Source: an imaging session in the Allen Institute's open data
# Inhibitory neurons of visual cortex surge between rewards and rise before a lick

In this mouse, the largest swings in the inhibitory neurons of primary visual cortex had little to do with the pictures on the screen. When the animal went without water for a while, nearly all the cells often climbed together into a state of high activity that could last most of a minute. A reward ended it within a few seconds, perhaps simply because the mouse stopped running to drink. On a faster timescale, a smaller group of deep cells rose just before the mouse began to lick, even when the picture had not changed and there was nothing to earn.

The visual signals were more dependable than the behaviour. In most cells, the first response to a change of picture was about as strong when the mouse ignored it as when it responded.

## The circuit and the experiment

Cortical inhibition comes from several families of neurons. Parvalbumin (PV) cells inhibit the cell bodies of excitatory neurons, and somatostatin (SST) cells inhibit their dendrites. VIP cells mainly inhibit other inhibitory cells. They and the Lamp5 family are concentrated near the surface, where input from other cortical areas and from arousal systems arrives. More activity in inhibitory cells therefore need not mean a quieter cortex.

Here all these families carried the calcium indicator jGCaMP8s, with nothing to tell them apart. The recording covers 791 cell bodies in a column 400 µm wide, in eight planes from 45 to 334 µm deep. That is roughly layer 1 to the bottom of layer 2/3, so even the "deep" cells lie in the upper cortex. Each plane was imaged 9.5 times a second. Activity is given as ΔF/F, the percentage by which fluorescence exceeds a cell's baseline, and differences are given in percentage points.

The mouse, a female of six and a half months, was head-fixed on a running disc and already trained on the task and its eight photographs. One picture flashed for a quarter of a second every three quarters of a second, and a lick just after it changed earned water. Licking too early postponed the change. On 175 occasions a flash was omitted. The hour of the task had five minutes of grey screen on either side, and the session ended with ten showings of a 30-second film.

Of 201 changes that could be scored, the mouse answered 129 (hits), after a median of 0.47 s, and missed 72. It also licked at 17% of comparable unchanged flashes. These guesses were brief, usually one to three licks, and recurred about every 4.3 s. No running or pupil measurements are available, and rewards are inferred from the long drinking bouts that followed 127 of the hits.

## Nearly all the cells surge together, and a reward ends it

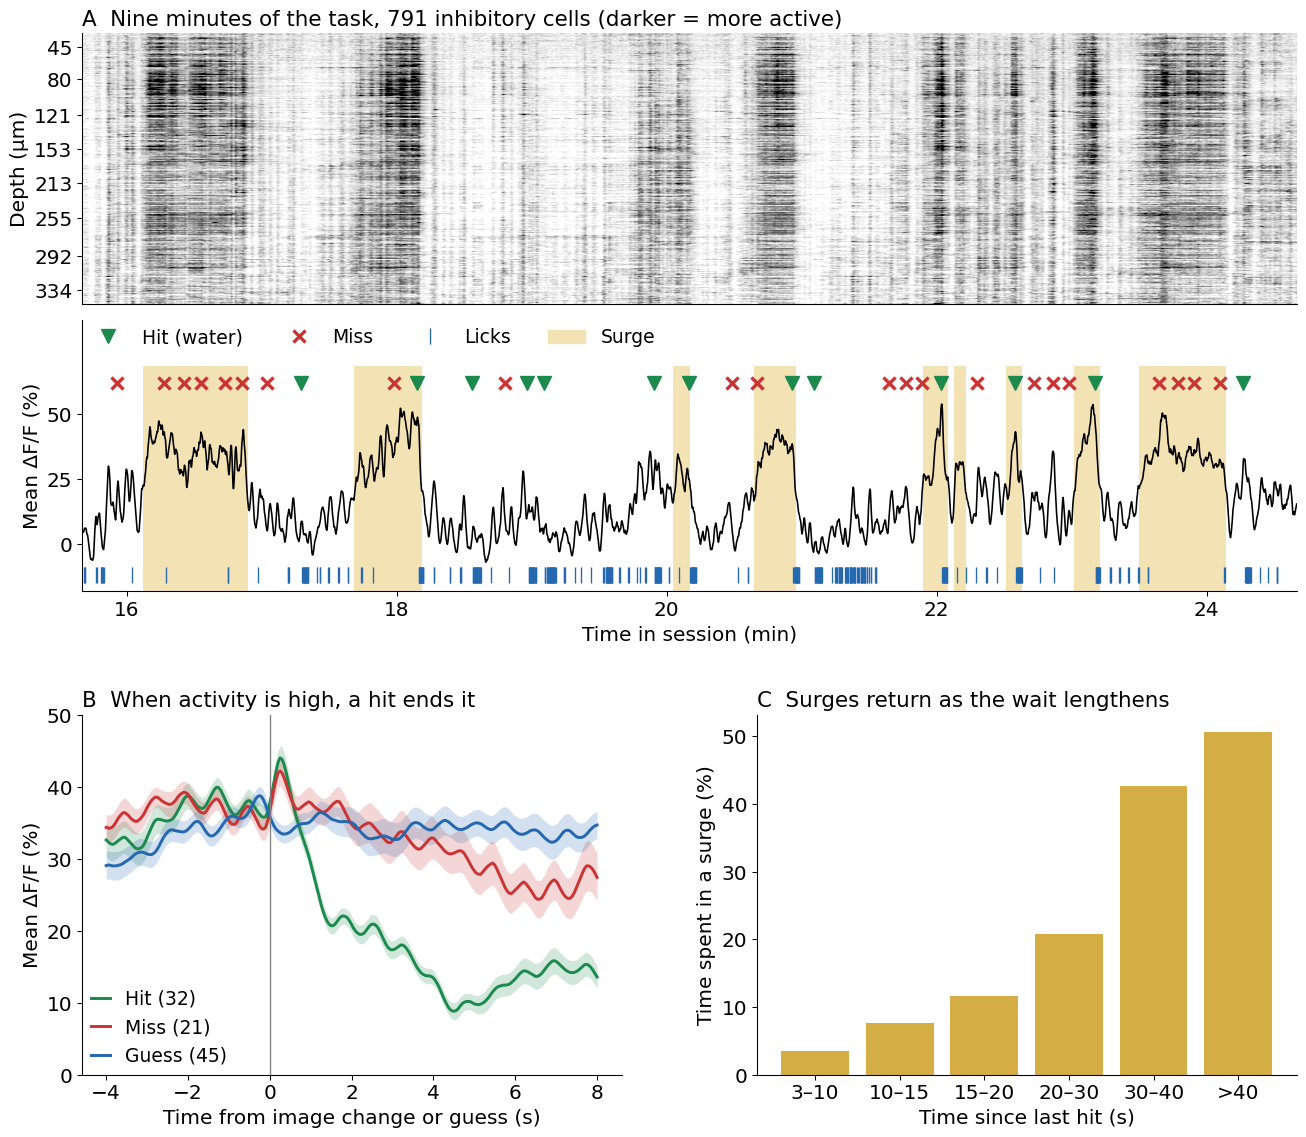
The population switched between a low level, averaging 8% ΔF/F, and a high one, averaging 35% (panel A). There were 44 of these surges, counting episodes that stayed above 20% for at least five seconds and peaked above 30%. They lasted a median of 14 s and up to 47 s, and they filled a fifth of the task, early and late alike. In all, 93% of cells took part. The median cell rose by 22 points, several times the 3 to 5 points by which a repeated flash typically moved a cell, although in the topmost plane it rose by only 4. Cell bodies brightened about twice as much as the surrounding mesh of fibres, the neuropil, so the signal is largely their own.

Twenty-six of the 44 surges ended within four seconds of a hit, where chance would give about six. When a hit came during high activity, the population fell from 38% to 13% by three to six seconds later, and half of that fall was complete 1.2 s after the picture changed (panel B; bands in all figures are standard errors). After a miss it only slid from 37% to 30%. After an unrewarded guess it hardly moved, from 35% to 34%. Neither seeing a change nor making a lick was enough. The fall went with getting the water and drinking it.

The cells then stayed low well beyond the three seconds of drinking. Surges occupied 5% of the time between 3 and 15 s after a hit, and 47% of the time once more than 30 s had passed (panel C). Part of this is simply that rewards cut surges short, but new surges also began about four times as often after a long wait.

Over all hits, 62% of cells were less active during drinking than before the change and 10% were more active, but the net fall came from the 32 hits that arrived during high activity. After the other 97, the mean barely moved: 26% of cells fell and 22% rose, most of the latter deeper than 200 µm. Reward activates most VIP cells across the cortex early in learning an auditory task (Szadai et al., 2022, eLife), but in this trained mouse few shallow cells rose during sustained drinking.

The likeliest explanation for the surges is ordinary: the mouse runs or becomes restless while it waits, and stops to drink. Locomotion raises the activity of VIP, SST and PV cells during visual stimulation (Pakan et al., 2016, eLife), and the acetylcholine-releasing axons in visual cortex signal locomotion in an on-or-off manner (Yogesh and Keller, 2024, eLife). Such an input could produce a two-level state like this one. Without a record of running, that remains a guess, and so does any direct effect of reward on these cells.

## A surge does not blind the mouse

The stretch in panel A happens to contain many misses, but the full hour is less striking. The mouse caught 60% of changes that arrived during high activity and 66% of the others, a difference well within chance, though 53 such changes are too few to exclude a modest cost. What did differ was guessing, which fell from 20% of eligible flashes to 9%.

The cells also remained informative. Their joint response to one flash identified which of the eight pictures had appeared on 59% of held-out flashes during surges and 50% outside them, where chance is about one in eight. The surge thus looks like a state of strong visual responses and less impulsive licking. It may be that one shift in arousal produces both. Nothing here shows that the inhibitory cells themselves restrain the licks.

## Shallow cells fill the gaps, and deep cells follow the pictures

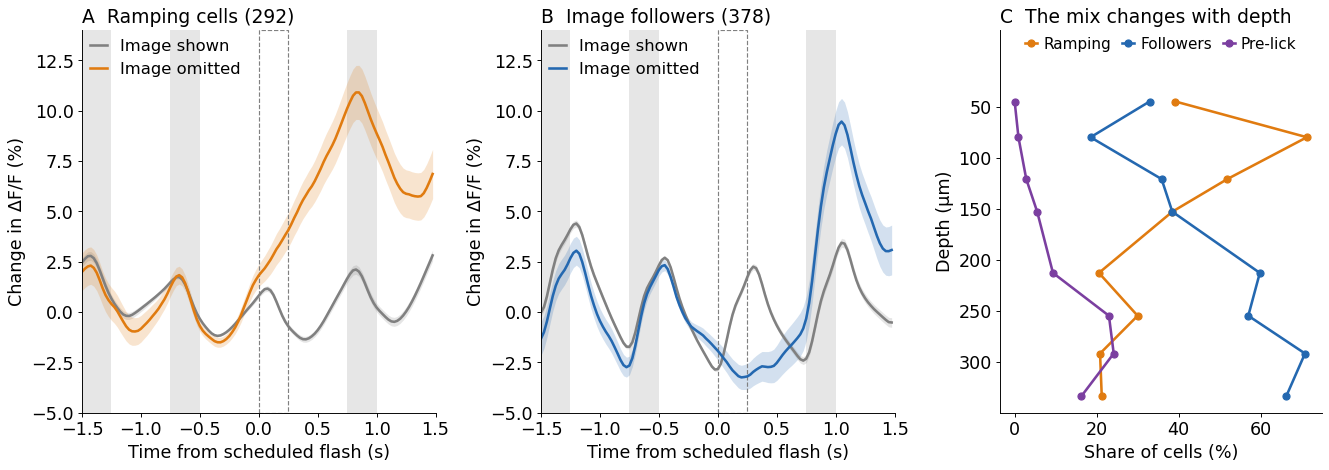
The flashes set the rhythm of 85% of the cells, which fell into two groups by the timing of their peak. The 378 followers rose when a picture appeared and peaked 0.3 s later (panel B; grey bars mark flashes). The 292 ramping cells began climbing about 0.35 s before each flash, peaked just after its onset and then fell (panel A). For them, a familiar picture acts mainly as a brake.

The mix changed with depth (panel C). In the top three planes, 56% of cells ramped and 29% followed. In the bottom three, 24% ramped and 65% followed. Ramping cells were commonest at 80 µm, where they made up 71%, while the plane at 45 µm was more evenly mixed. The gradient in timing survived a stricter removal of neuropil light. Deep cells also cared more about which picture was shown: 51% distinguished among the eight on flashes away from licks, against 20% near the surface. Counting every repeat raises these shares to 80% and 45%.

When a flash was omitted and the mouse was not licking, the ramping cells went on climbing until the next picture arrived, reaching 11 points above their usual level. Their slope was 13 points per second before the flash was due and 11 afterwards, so nothing marked the moment at which the expectation failed. The followers stayed low through the gap, then answered the next picture more than twice as strongly as usual. Overall, omissions raised 30% of cells and lowered 10%.

This much is familiar. VIP cells ramp between familiar images and through omissions (Garrett et al., 2020, eLife), and spiking in visual cortex ramps through an omission without interruption (Nitzan and Buzsáki, 2025, Science Advances). The ramping group therefore probably contains many VIP cells, and the followers many PV and SST cells.

What this session adds is the tie to the surges. Ramping cells, deep as well as shallow, carried them most strongly, with a median rise of 38 points against 14 in followers. Their swing with each flash also grew, from 1.6 points outside a surge to 4.5 inside. A simple account is that ramping cells receive a steady drive set by the animal's state, and each picture briefly interrupts it through inhibition from the followers.

## A deep group rises before the mouse licks

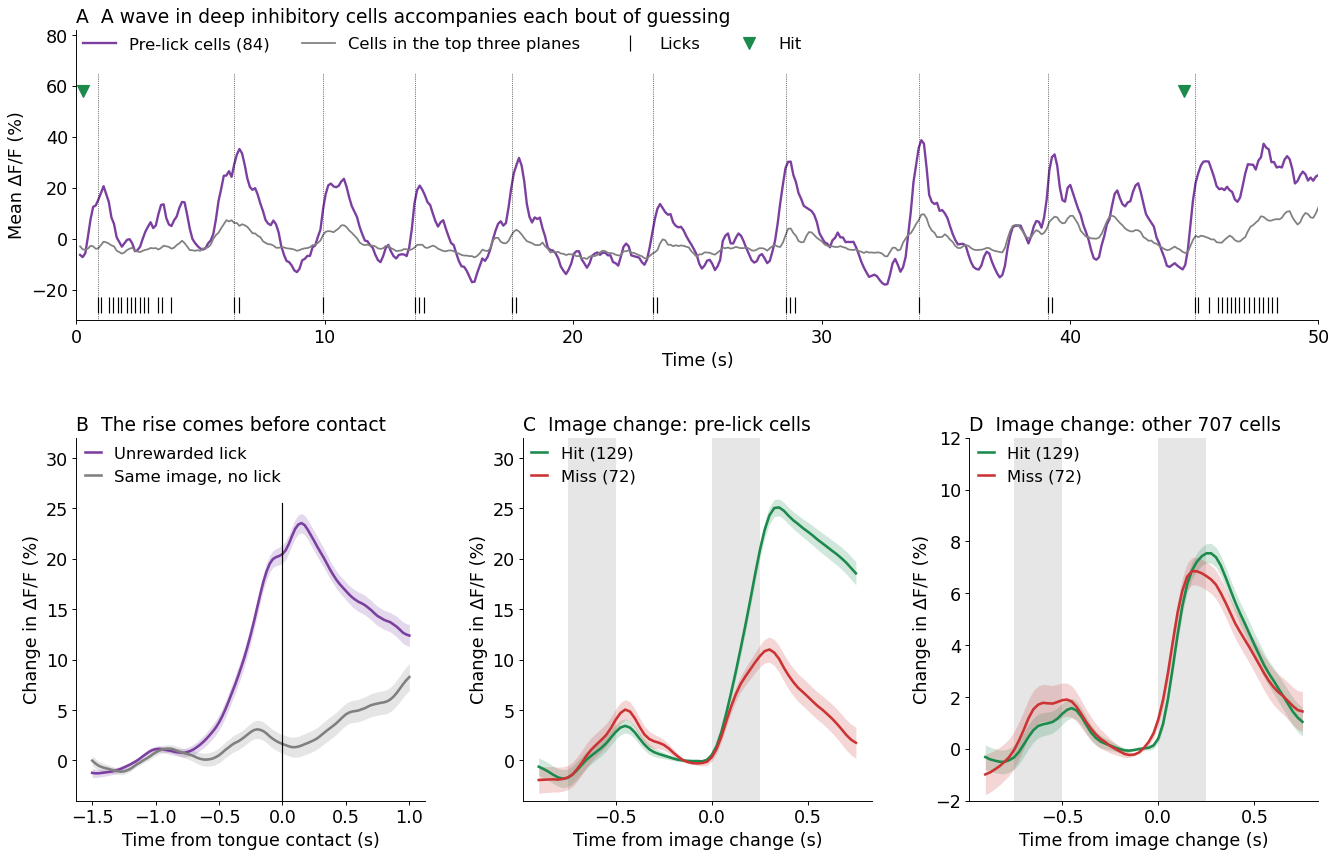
The mouse's habit of guessing separates action from both visual change and reward. Around 312 isolated guesses, 60% of cells were more active than at matched moments with the same picture, similar preceding activity and no lick. Another 7% were less active. In 84 cells the rise was large, more than half the standard deviation of the cell's activity. These pre-lick cells made up 22% of the bottom three planes and only 1% of the top three. Most of them, 68, were also image followers.

Together they produced a wave with each bout of guessing (panel A). On guesses that had not been used to pick the cells, the wave was 22 points high. It reached a fifth of that height about 0.4 s before the tongue touched the spout, and half of it 0.2 s before (panel B). Its timing followed the lick. As licks came later after a flash, from 0.34 to 0.76 s, the wave's midpoint moved from 0.11 to 0.48 s.

The wave belonged mainly to the start of a bout. A single lick came with 17 points and three licks with 21. On hits outside surges, the cells rose by 25 points at the first lick and kept only 8 during steady drinking, at five licks a second. That argues against licking merely shaking the brain. So does the fact that these cell bodies brightened about three times as much as their surroundings. Nor was the wave a small surge, because a cell's share in one said almost nothing about its share in the other.

The wave did not need a picture. It accompanied the eight isolated licks on the grey screen before the task, although it was weak for the eight after the task. It did not need a lick either. In the task, 77% of the group's large waves coincided with the start of licking, against 34% by chance. On the opening grey screen the group made 34 such waves, about seven seconds apart, and only six came with a lick.

These cells therefore probably report something broader than a command to the tongue, such as a brief arousal or a shift of posture, which the task has tied to licking. PV and SST cells pool local excitation, so they could inherit the signal from excitatory neighbours that receive input from motor areas. The lead of 0.2 s does not show that they take part in the decision, since the body starts moving before the tongue arrives.

## The cells register the changes that the mouse misses

A new picture drove the population about three and a half times as strongly as the repeat just before it. Between 50 and 250 ms after onset, 52% of cells responded more to the change, and none responded reliably less. The extra response was gone by the second showing. Adaptation of the inputs to the repeated picture, with fresh inputs recruited by the new one, is the simplest explanation.

This early signal was 6.6 points on hits and 6.4 on misses. On held-out trials, the pattern across cells ranked a change above a preceding repeat 90% of the time for hits and 87% for misses. The mouse's two worst pictures drew an answer on only 32% of changes, against 74% for the other six. Yet the cells signalled those changes just as well, at 88% against 89%. The mouse also guessed less while those two pictures were repeating, on 8% of flashes against 20%. It seems to have been reluctant to lick at them, although its cortex registered their arrival.

The pre-lick cells differed most (panel C). They already gave 11 points on hits and 7 on misses in the early window, a gap that remained after allowing for picture and prior activity. Between 0.3 and 0.75 s the figures were 21 and 5. The other 707 cells had nearly the same average response on hits and misses (panel D, on a finer scale), but that average hides opposite effects. Few differed early, but in the later window 93 were more active on hits and 115 less active.

Most misses thus did not come from a change failing to reach this patch of cortex. They probably arose where the signal is turned into action, and the differences between hits and misses here may be an echo of that outcome.

## The same patterns appear with nothing on the screen

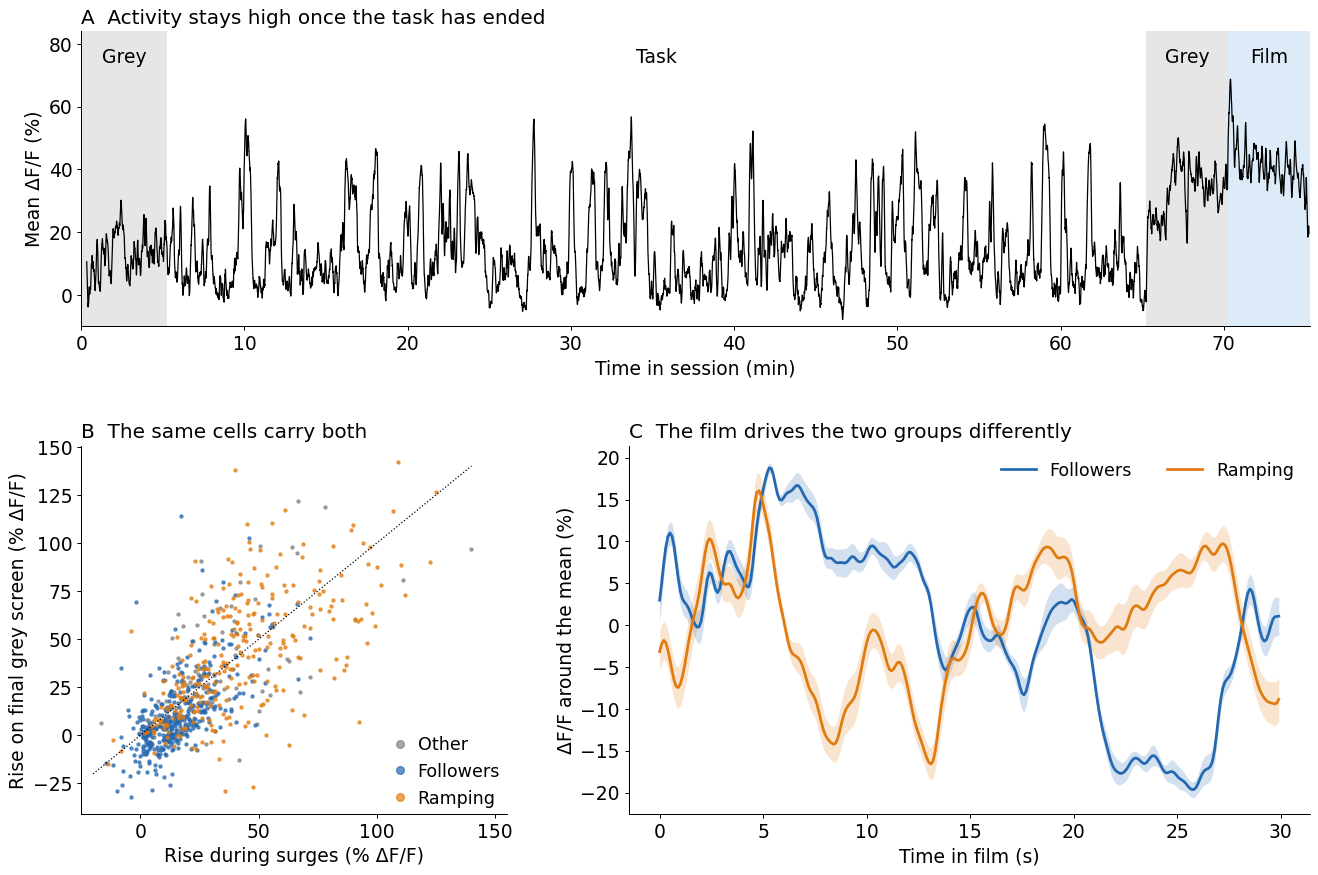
Within about three seconds of the last flash, the population rose, and it stayed up (panel A). It averaged 23% for the first minute, while the mouse went on licking, and 36% once the mouse had given up. Over the whole five minutes of blank screen it averaged 33%, close to the surge level. The cells that had risen most in surges rose most here too, with a correlation across cells of 0.72 (panel B).

This was more than an endless omission. The first step lifted the followers, by 20 points, as well as the ramping cells, by 33, whereas an omitted flash leaves followers low. The same grey screen before the task also gave only 13%, although the baseline is less certain that early in the recording. The rise probably reflects the state of an animal whose rewards have stopped, and which may have begun to run. Slow drift is an unlikely cause, since the rise was sudden and the focus moved less than 3 µm over the session.

Finer structure was also present without a stimulus. Pairs of cells that fluctuated together on the opening grey screen did so in the task as well. The two sets of pairwise correlations agreed at 0.71, and at 0.60 with the population-wide swing removed. The pre-lick cells were already a group before the first picture, with a mean correlation of 0.30 against 0.17 for random cells at the same depths. Shared inputs or standing connections probably define these groups, and the task recruits them.

## A film reaches almost every cell

About 95% of cells followed the film reliably, including some nine in ten of those that had shown no preference among the photographs. For the median cell, the averages of odd and even showings correlated at 0.85. This need not mean finer selectivity, since a cell could follow a film by tracking only its brightness or contrast.

The two groups defined by the flashes stayed distinct (panel C). Followers were most active in the first half of the film and fell well below their mean for several seconds near the end, just when ramping cells were high. The two time courses were mildly opposed, with a correlation of −0.29. VIP and SST cells are known to prefer weak and strong contrast respectively (Millman et al., 2020, eLife), so passages of differing contrast could favour each group in turn. The film's content was not available to test this. It also played while the population was in its high state, which may have made its responses easier to see.

## What one session can say

These results come from one column in one mouse on one day. They show three things overlaid in the same inhibitory population: a slow state that is strongest in the ramping cells and ends with reward, a fast wave in deep cells at the start of an action, and an early visual signal that is largely indifferent to what the mouse does next.

The family names attached to these groups are inferences. Other work shows that a cell's dependence on arousal varies systematically with its molecular subtype (Bugeon et al., 2022, Nature). The most useful next steps would be to learn whether the pre-lick cells are one such subtype, and whether any of the surge remains once running is accounted for.

